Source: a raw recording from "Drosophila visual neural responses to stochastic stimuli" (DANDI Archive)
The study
The authors alter ion channel expression in single cell types of the fly motion-detection circuit and ask how the timing of excitatory and inhibitory inputs relates to the speed tuning of the direction-selective cells T4 (light edges) and T5 (dark edges).

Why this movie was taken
It is one of many recordings across genotypes, not chosen for its content. The label (T4T5_GC6f_CT1) suggests a genetic control: CT1 driver, no manipulation. A living female Drosophila melanogaster is imaged by two-photon microscopy (930 nm) in the optic lobe; T4 and T5 carry GCaMP6f, brighter as calcium rises. Left: fluorescence. Right: dF/F against each pixel's 25th percentile in this clip, black -54.9%, white +621.3%, dim pixels damped. The clip covers 0 to 59.69 s, 195 frames, each averaging 4 raw frames (first 780 of 12762), timed at the stated 13 Hz (the series header says 3 Hz, taken as an error). Stimuli were used in the session, but what was shown here, and when, is not stored. Stripes or uniform flicker are probably stray stimulus light. Frames appear already motion-corrected; 53 strongly shifted raw frames were moved back, so black margins and jumps may occur. Smoothed 1 px, fixed contrast, enlarged 2x; scale unknown, orientation uncertain.

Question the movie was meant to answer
How does calcium in T4 and T5 cells change, where and when, during a visual stimulation session in a fly without channel manipulation?

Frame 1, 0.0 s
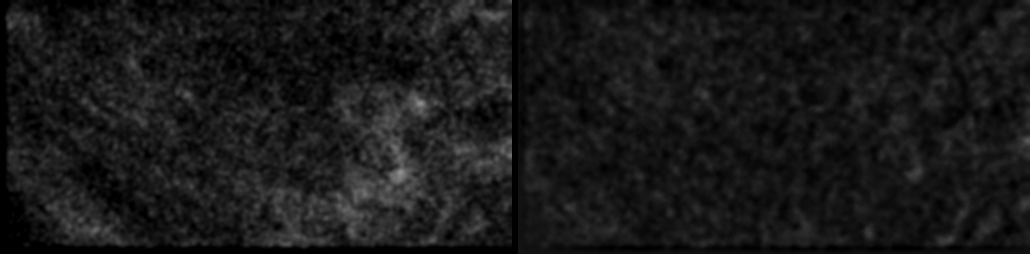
T4 and T5 cells compute the direction of visual motion in the fly's optic lobe. T4 dendrites in medulla layer 10 collect signals about light edges, and T5 dendrites in lobula layer 1 collect signals about dark edges. Both send axons to the lobula plate, where four layers each represent one direction of motion. From other work, each dendrite combines excitation with spatially offset, differently timed inhibition, so that motion in the preferred direction depolarises the cell and opens voltage-gated calcium channels. CT1, a wide-field GABAergic neuron, supplies part of that inhibition, compartment by compartment. Here CT1 is probably unmanipulated, so this fly should show the normal responses against which altered channel expression is compared.

At the start, the T4/T5 population is near its resting calcium level. GCaMP6f is dim, and dF/F is close to zero almost everywhere, with no column or layer standing out. An irregular patch of neurites is somewhat brighter and holds two compact spots, possibly terminals or thick neurites. Because dF/F there is barely raised, this brightness probably reflects dense or strongly expressing processes more than activity. The fine grain is mostly photon noise, and the faint diagonal bands could be neuropil layers or stray light, so I cannot yet assign dendrites and axons.

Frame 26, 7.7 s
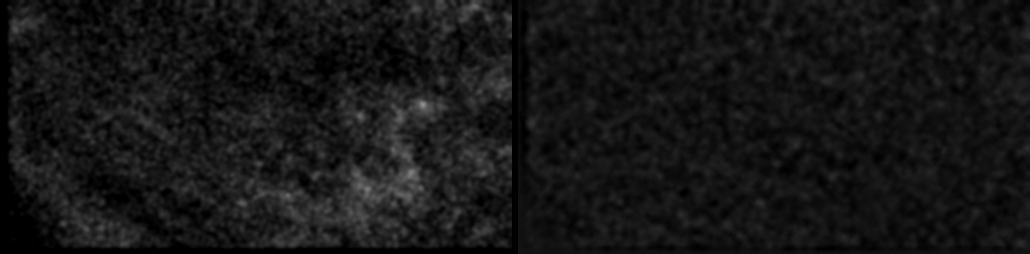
The T4/T5 population stays at rest: across these 7.7 s no layer or column shows a sustained calcium rise, and dF/F remains near zero throughout. The cells are probably seeing no effective motion, such as a blank screen or a stimulus outside their receptive fields. In other work, T4 and T5 calcium signals are strongly rectified, so small voltage changes at rest leave little trace. A brief, weak transient could still be lost in the noise.

The irregular bright patch of neurites persists with flat dF/F, and its upper compact spot keeps reappearing in the same place, which supports reading it as dense or strongly expressing processes. The lower spot needs a correction: its slight dF/F at the start was gone by about 1 s, so it was not purely structural. It may have been a small calcium signal decaying, but the brain moving slightly through the focal plane is at least as likely, because faint outlines elsewhere in dF/F vanished with it.

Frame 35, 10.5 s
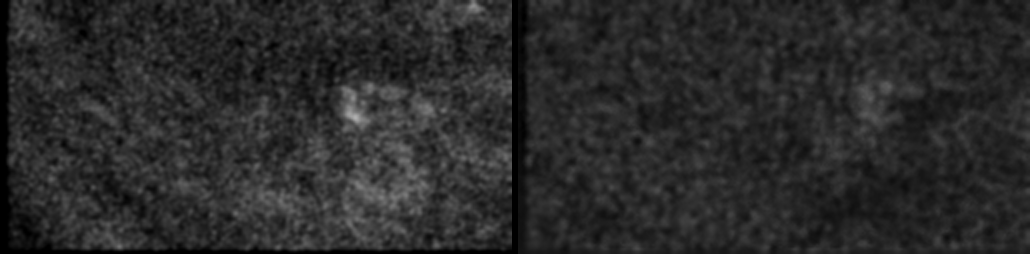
A small group of T4/T5 neurites beside the persistent upper spot raises its calcium, probably because something moving on the display has reached its receptive fields. The cluster is emerging at 9.8 s, stands out as compact blobs at 10.2 s and is about as strong at 10.5 s, while the upper spot itself does not brighten. A few neighbouring cells or terminals depolarising enough to open voltage-gated calcium channels would look like this. Landmarks in the patch move only slightly over these time points, so a change of plane is the less likely explanation, though not excluded for so small a signal.

The whole field has also been brightening steadily since about 8.3 s, including areas without resolved neurites. That is probably stray light from a display whose bright area is growing, as when a light edge crosses it, rather than calcium. In other work, T4 and T5 hardly respond to full-field flashes (PMC13211874), so a local moving edge would explain the cluster better than the brightening alone.

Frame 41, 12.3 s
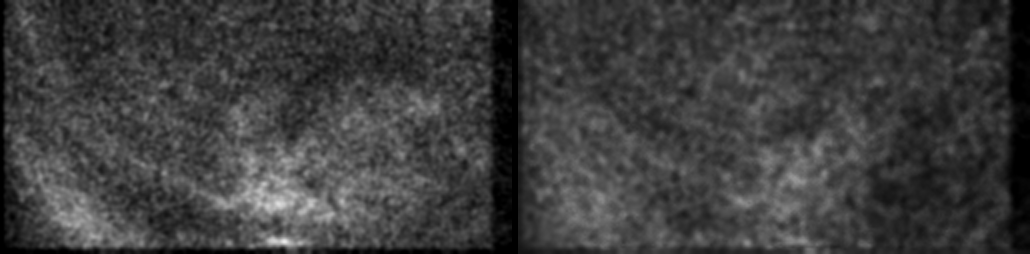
A wave of calcium is crossing the T4/T5 array, probably because a light edge is sweeping over one receptive field after another. At 11.4 s compact spots and thin oblique neurites brighten in previously dim neuropil, far from the patch. By 11.7 s a bundle of parallel processes beside them is brightest, by 12.0 s splayed neurites nearer the patch, and by 12.3 s two diffuse groups, one close to the patch and one in the outer band of neuropil. Each group falls within about 0.3 to 0.9 s as the next one rises.

Optic-lobe neuropils are arranged retinotopically (PMC5582866), so successive sites should follow the edge's path. Movement of the brain would not do this: landmarks in the patch shift only slightly, far less than the distance the activity covers. Other flies of the same dataset also show activity travelling or peaking at this time in the clip, which points to a shared stimulus.

Stray light has climbed to about its maximum by 12.3 s, so the display has been brightening. That would suit T4, which prefers light edges, but the signal cannot be separated from T5. The earlier cluster beside the upper spot has faded by 11.7 s.

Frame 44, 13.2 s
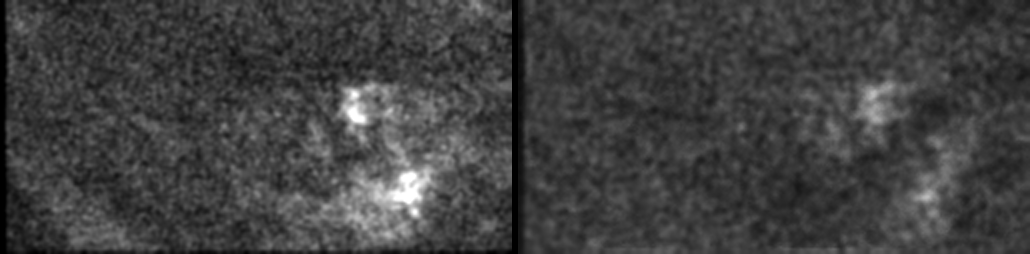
The calcium wave reaches the patch, so its T4/T5 neurites are now admitting calcium in turn. At 12.6 s the lower patch brightens to about twice its dark level, with coarse branches, as the groups that were active at 12.3 s fade. At 12.9 s it is still clearly raised, although dF/F looks nearly flat there: stray light adds a similar amount everywhere, which masks a moderate rise in tissue that is already bright.

At 13.2 s two clusters jump within one time point, the one above the patch about fivefold over its 12.9 s rise and a larger one at the patch's edge. Nearby landmarks lie close to their resting positions at that moment, so local depolarisation is the better explanation. The order, from distant neuropil to patch to patch edge, fits an edge continuing across neighbouring receptive fields.

A brief displacement is still visible at 12.6 s, when paired light and dark streaks show the processes offset from their usual places. It blurs the outlines of the patch, but it is small and largely over by 13.2 s.

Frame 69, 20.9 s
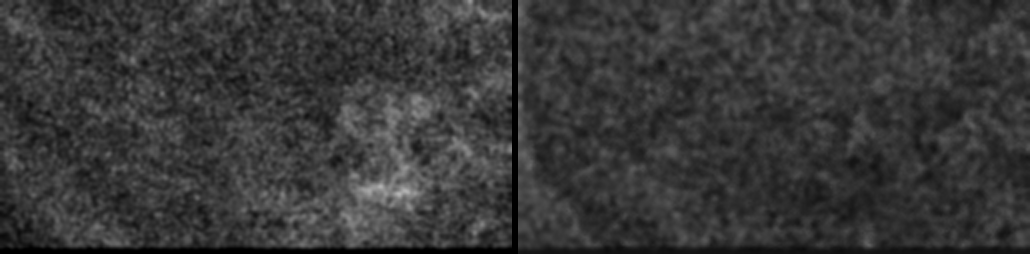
The calcium wave passes on toward the tissue edge and most T4/T5 cells recover, but a few hold raised calcium for seconds. At 13.5 s activity has moved from the patch-edge cluster to neurites farther out. The patch-edge cluster loses most of its signal by 14.5 s, a decay fast enough for GCaMP6f after a brief influx.

The upper cluster behaves differently. It peaks at 13.5 s, is still about twice its dark level near 17 s and is fading slowly at 20.9 s. A branching chain toward the tissue edge rises around 16.0 s, stays up until about 19 s and then declines, keeping its shape and place. The field offset is steady meanwhile, so prolonged calcium entry in a few cells is more likely than drift, though a slow focus change remains possible. Whether anything was moving on the display then is unknown.

Stray light is at a plateau from about 12.5 to 20 s, so the display probably stayed bright. The light adds about the same amount to dim and bright tissue, which leaves dF/F lower in the strongly labelled lower patch. That dip is no sign of missing processes.

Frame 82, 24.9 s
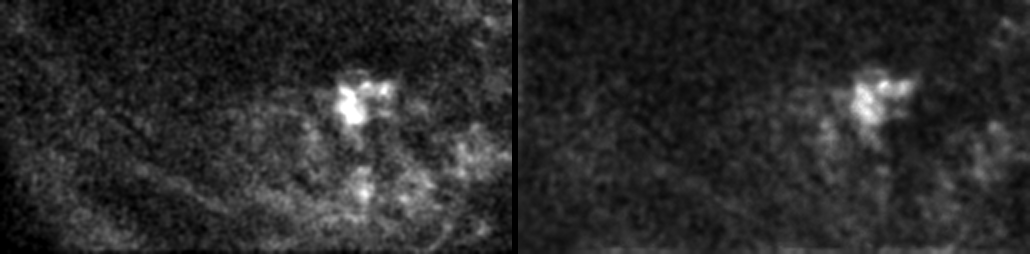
A second calcium wave is crossing the T4/T5 array, this time while the display is probably darkening. Stray light has been falling since about 20.3 s, yet no strong rise appears until about 23.4 s, so the dimming alone is not what drives these cells. A thin oblique neurite brightens at 23.4 to 23.7 s, and by 24.3 s a diffuse group beside the patch has joined it. At 24.6 s the oblique process, a spot at its far end and an arbor beside the patch are all raised.

At 24.9 s the lobed upper cluster becomes the brightest structure so far, while spots appear below it. The wave again runs from the distant neuropil toward the patch, as at 11.4 to 13.2 s. A dark edge taking the same path as the earlier light edge would explain this, and darkening favours T5, although T4 cannot be excluded.

The brain does shift a little between 23.7 and 24.6 s, but the tissue is close to its resting position again at 24.9 s. The jump in the upper cluster is therefore probably mostly calcium.

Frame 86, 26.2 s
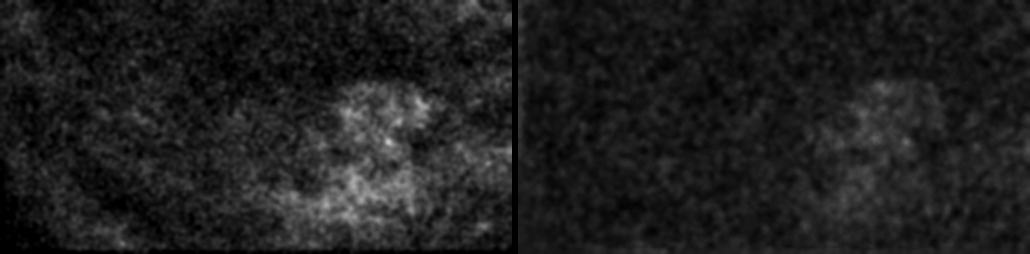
The second calcium wave peaks in the upper T4/T5 cluster, moves through the patch and then dies away. The cluster's lobes stay recognisable in nearly the same place from 24.9 to 25.8 s; their signal is highest at 25.2 s, about half that by 25.8 s and a third by 26.2 s. A fall over about a second fits GCaMP6f decay after a few cells were briefly depolarised.

The patch below peaks later, at 25.5 s, where it is about three times its dark level, and the chain toward the tissue edge peaks with it. The outermost lobe of the upper cluster is the last to rise, at 25.8 to 26.2 s. This order, from the arbor beside the patch to the cluster, the patch and the outer lobe, is what an edge reaching neighbouring receptive fields in turn should produce.

Landmarks stay within a small shift of their places throughout, so movement is unlikely to cause the delays or the shared fall. Stray light is still decreasing and almost at its minimum, so the edge is probably dark. Which cells are T5 cannot be told here.

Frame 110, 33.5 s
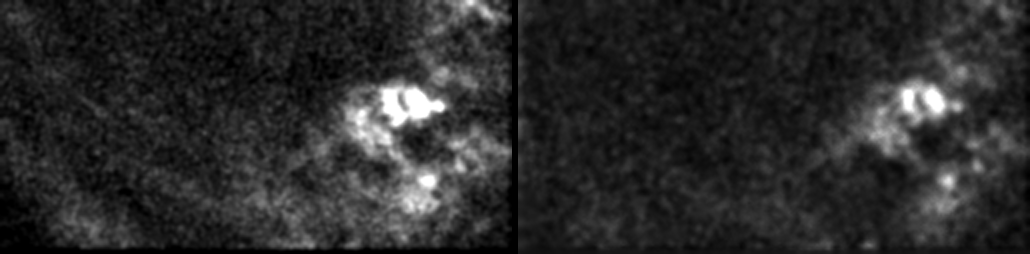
The T4/T5 population first returns to rest and then, from 33.2 s, begins its strongest calcium rise so far. By about 27.1 s the upper cluster is close to its dark level, and from 27.4 to 32.3 s stray light is at its minimum and dF/F is flat, so a dark, unchanging display evokes nothing.

At about 33 s stray light starts to climb again. At 33.2 s neurites at the tissue edge and the outermost lobe of the upper cluster light up first. By 33.5 s the lobes of the cluster are several-fold above baseline, an arc of neurites beside it and a compact spot below rise more weakly, and the tissue-edge neurites have already dimmed. The activity is moving inward from the tissue edge, the reverse of the two earlier waves.

A light edge entering from the opposite side of the visual field would explain both the reversal and the fact that the wave starts early in the brightening instead of late. The unlabelled pocket stays in place and landmarks move very little, so a shift in plane is an unlikely cause.

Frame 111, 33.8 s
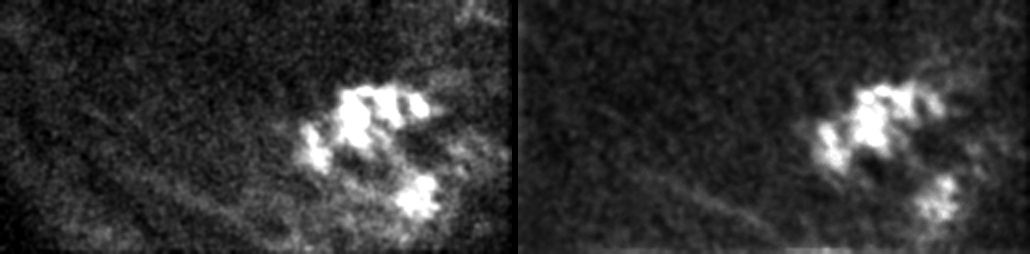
The T4/T5 calcium rise spreads within 0.3 s from the upper cluster to its neighbours, as adjoining cells are recruited in turn. The arc of neurites, only weakly raised at 33.5 s, is now several-fold above baseline, and a separate two-lobed group beyond it has lit up from near rest. The compact spot below broadens into a bright cluster. Meanwhile the outermost upper lobe has passed its peak and begins to fade in place, and the neurites at the tissue edge that led the wave have dimmed further.

T4/T5 neurites are arranged retinotopically, so an edge crossing neighbouring receptive fields should produce this order, with new cells admitting calcium while the first ones clear it. Stray light is climbing at the same time, so a light edge, and hence T4, is the likely driver.

The unlabelled pocket persists and nearby landmarks are almost unmoved, so sliding tissue cannot explain the pattern. The long oblique processes that become clearer in the distant neuropil, also in dF/F, are therefore probably fibres filling with calcium ahead of the main front, perhaps axons of cells already being excited.

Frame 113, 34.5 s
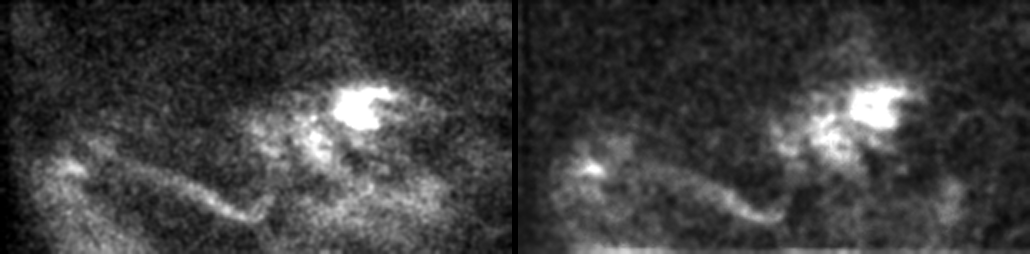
The calcium wave moves on through the T4/T5 array toward the distant neuropil. At 34.2 s the upper cluster and the two-lobed group beside it are still several-fold above baseline, the latter at its peak, while the outermost lobe has lost more than half its signal. Neighbours clearing calcium in the order in which they gained it is what a passing edge should leave behind.

By 34.5 s the cluster below has lost more than half its 34.2 s signal, and an arbor beyond the two-lobed group has risen strongly. A curved neurite or bundle appears at the same time, with a compact spot at its far end. The simplest explanation is that one set of columns has just been excited and is filling with calcium along its processes, from one neuropil to another.

The brain does shift briefly at 34.5 s, which blurs the two-lobed group and changes the outline of the upper cluster. The offset is small compared with the distance the activity has travelled, and the whole curved process could not be revealed by it alone. Exact amplitudes at this time point are less reliable.

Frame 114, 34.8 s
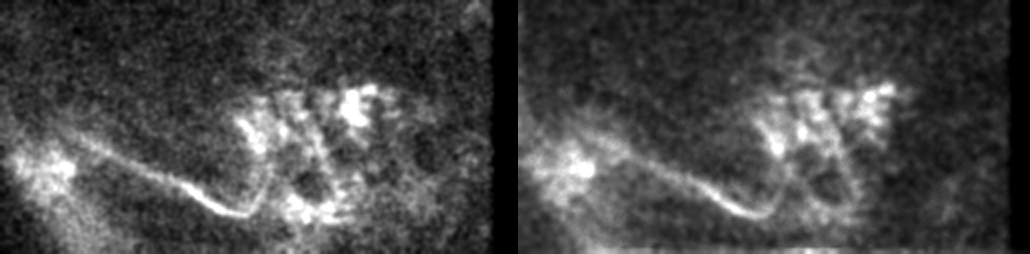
A newly excited set of T4/T5 processes is lit along its whole course, and this shows how the parts join up. The curved bundle is now sharp from a bright cluster in the outer neuropil to a hooked end that turns up into a lobed arbor, and a thinner process runs from this arbor down to a band of blobs beside a rounded unlabelled pocket. Cluster, bundle and arbor all peak together at 34.8 s. T4 dendrites lie in the innermost medulla and their axons end in the lobula plate (PMC5582866), so dendrites, axons and terminals of a few columns would look much like this. That assignment is a guess, since no layer is marked.

The front has moved on from the patch: the upper cluster is down to about half its peak and the edge cluster below has nearly emptied. Calcium clearance behind the edge is the likely reason, because landmarks are again close to their usual places. The black margin that appears here comes from realigning frames and is not a sign that the tissue jumped. In two other control flies, similar curved bundles with clusters at their ends light up at almost the same time.

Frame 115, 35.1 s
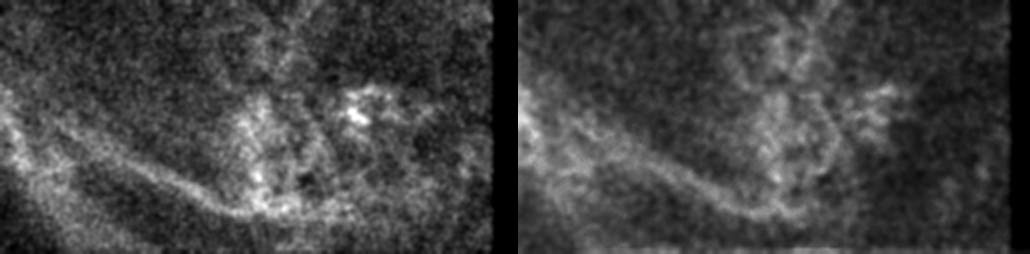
The T4/T5 processes that peaked at 34.8 s are already losing calcium as the wave passes on. The lobed arbor falls by about a third, the outer cluster by about half and the curved bundle by about 40 per cent within 0.3 s, all while they remain recognisable. Several connected parts declining together is what clearance after a brief shared influx should look like, although the hook of the bundle and the rounded pocket are less distinct, so some blur from movement within the averaged frames adds to the loss.

A new group of thin processes brightens above the arbor, farther along the array. Calcium clearance alone would not add these, but an advancing edge would: the next receptive fields are being reached. In the outer neuropil the signal now lies in a band along the tissue edge.

The upper cluster stays in place and continues to fall, to less than a third of its 33.8 s peak. Its cells were excited more than a second earlier, so this is consistent with their clearing calcium after the edge has left their receptive fields.

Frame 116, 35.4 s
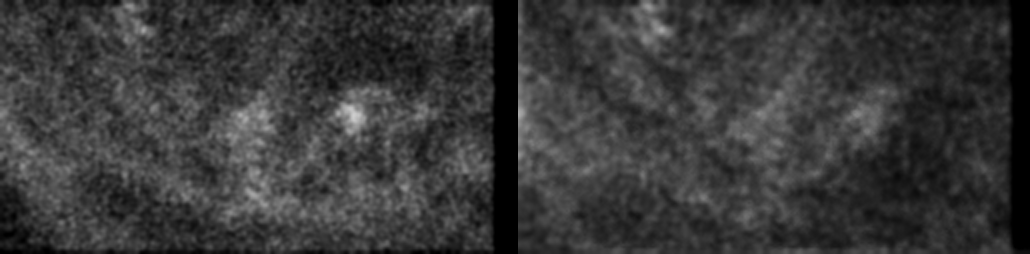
The calcium wave is leaving the imaged part of the T4/T5 array. Within 0.3 s the arbor and the curved bundle fall to about half of their 35.1 s level, the band at the tissue edge fades, and the processes above the arbor lose most of their signal. Their shared fall fits continued clearance, with some loss of sharpness probably from movement within the averaged raw frames.

A small pair of compact spots now rises in the distant neuropil, beyond the processes that were active 0.3 s earlier. Landmarks elsewhere are close to their usual positions, so these are probably terminals or thick neurites of the next few columns, depolarised as the edge reaches their receptive fields. They mark the far end of a sequence that began at the opposite tissue edge at 33.2 s and crossed most of the field in about 2 s.

The upper cluster keeps one compact bright spot with a modest rise. Its decline has slowed compared with the previous steps, so a few of its cells may be holding some calcium.

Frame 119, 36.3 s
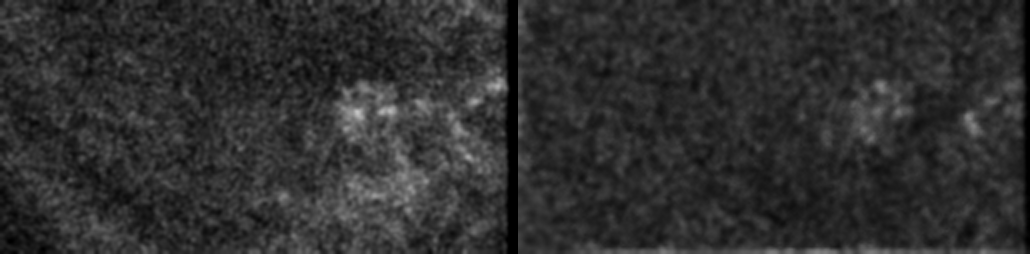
The wave has passed and most T4/T5 processes have cleared their calcium. The arbor and curved bundle are near rest by 35.7 s, and the distant pair of spots falls by about half at 35.7 s and is nearly gone by 36.0 s, as expected of the last columns reached by the edge. A shift of the tissue at 35.7 s blurs the patch for one time point; its arc-like outline and lower band are recognisable again by 36.0 to 36.3 s.

The upper cluster is an exception. It stops falling and stays at about twice its dark level through 36.3 s, and the branching chain toward the tissue edge rises over the same second. Both remain in place, so a few cells here are probably still admitting calcium after the edge has gone by, much as the same two sites did from about 16 to 19 s.

Stray light is meanwhile still climbing, so the bright area on the display is probably still growing outside these receptive fields. Brightening alone therefore does not keep the rest of the population active.

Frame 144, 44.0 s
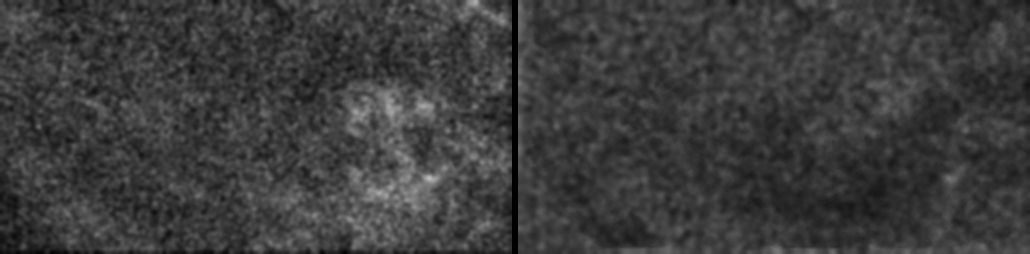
Most of the T4/T5 population stays near resting calcium while the display is probably bright and steady, but the upper cluster holds a modest rise throughout. Stray light reaches its plateau at about 38 s. Allowing for that light, the cluster stays nearly twice its dark level until about 44 s, with only small fluctuations; the two compact spots at 40.0 s are one of these and not a separate event. dF/F looks almost flat because stray light raises the surroundings too. The chain toward the tissue edge fades gradually between 36.3 and 39 s and is weak afterwards.

A sustained rise at one site, during a bright phase and after an edge has passed, repeats what the same cluster did from 14 to 20 s. Prolonged calcium entry in a few cells is the likelier cause; a slow difference in focus between bright and dark phases cannot be excluded.

Short shifts blur the tissue at 38.5 to 38.8 s and again near 43 s. Paired light and dark outlines in dF/F at the first of these are displacement, not activity. The lower patch is at its resting level, so its slightly low dF/F is again the effect of added light.

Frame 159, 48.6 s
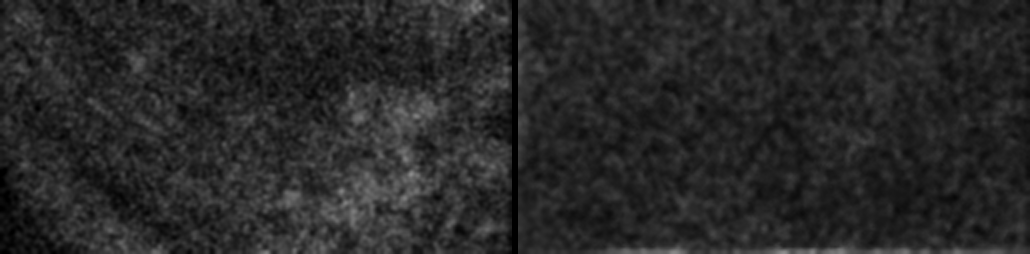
A fourth calcium wave crosses the T4/T5 array, beginning as stray light starts to fall, so a dark edge is the probable stimulus. At 45.2 to 45.5 s compact neurites at the tissue edge light up first. The upper cluster peaks at 45.8 s, its outermost lobe most strongly, and fades over the next second. Neurites beside it peak at 46.8 s, a mesh of oblique processes beyond them at 47.1 s, and faint signal reaches the more distant neuropil by 47.4 s.

Activity thus moves from the tissue edge inward, in the same direction as at 33.2 to 35.4 s and opposite to the two earlier waves. Each site rises in place, and another fly of the dataset shows a sweep along the same axis at the same time, so displaced tissue is not the cause. The black margin at 45.5 s comes from realigning frames. Darkening favours T5, though T4 is not excluded.

From 48.0 s dF/F is evenly low while stray light goes on falling. Dimming of the display without an edge in these receptive fields evidently does not excite them. The thin oblique neurites still visible belong to the normal resting view.

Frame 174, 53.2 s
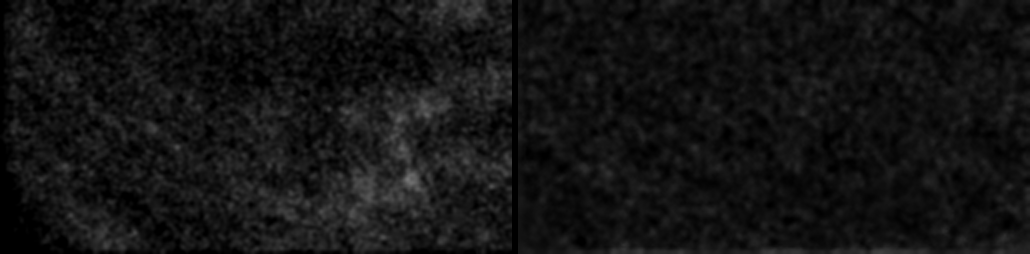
The T4/T5 population stays near resting calcium throughout this interval: dF/F remains flat, and no neurite or layer shows a sustained rise. The upper cluster, the site of the strongest transients and of a held rise while the display was bright, is now diffuse and unraised, so its cells are not being driven.

Stray light goes on falling until about 51 s, including where no neurites are resolved, and then stays at its minimum. The dark edge that probably evoked the wave at 45.2 to 47.4 s has therefore left these receptive fields, and the rest of the darkening passes without a response. T4/T5 cells in this fly seem to follow local motion and not the overall light level, in line with other work in which they hardly respond to full-field flashes (PMC13211874).

As the added light fades, the patch's band and the neurites around the rounded unlabelled pocket stand out better. A brief shift at 51.1 s blurs these and leaves faint streaks in dF/F. The compact spot at the patch's edge at 53.2 s has almost no extra dF/F, so it is probably a strongly labelled process in focus.

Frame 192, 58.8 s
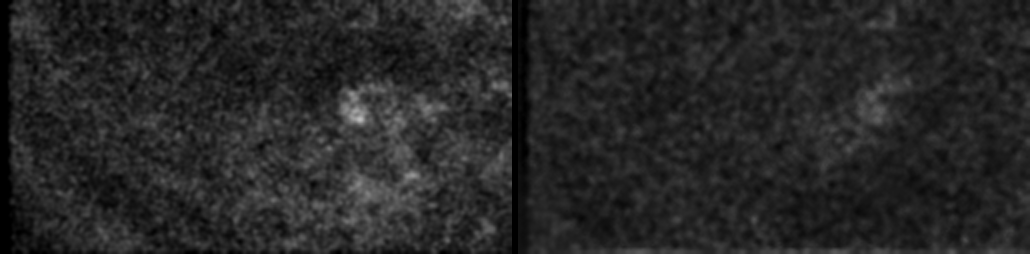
The T4/T5 population stays at rest until about 58 s, and then a few cells at the upper cluster admit calcium. From 53.2 to 57.8 s dF/F is flat and stray light lies at or near its minimum, so an apparently dark, unchanging display again evokes nothing.

Stray light starts to climb at about 57 s. By 58.8 s a compact, two-lobed cluster stands out where there was only faint, diffuse signal, almost doubling its dark level, while the lower band does not rise. The timing and the site match those of 9.8 to 10.5 s closely: the same neurites brightened then, about the same time into an earlier brightening of the display, and the whole light cycle repeats after about 49 s. A repeated response to the same stimulus, probably a light edge starting across the display again, is therefore the best explanation.

A small lateral offset accompanies this, and the unlabelled pocket is less sharp partly because stray light reduces contrast. Movement could change the amplitude, but it would not be expected to recur at the same point of the light cycle.

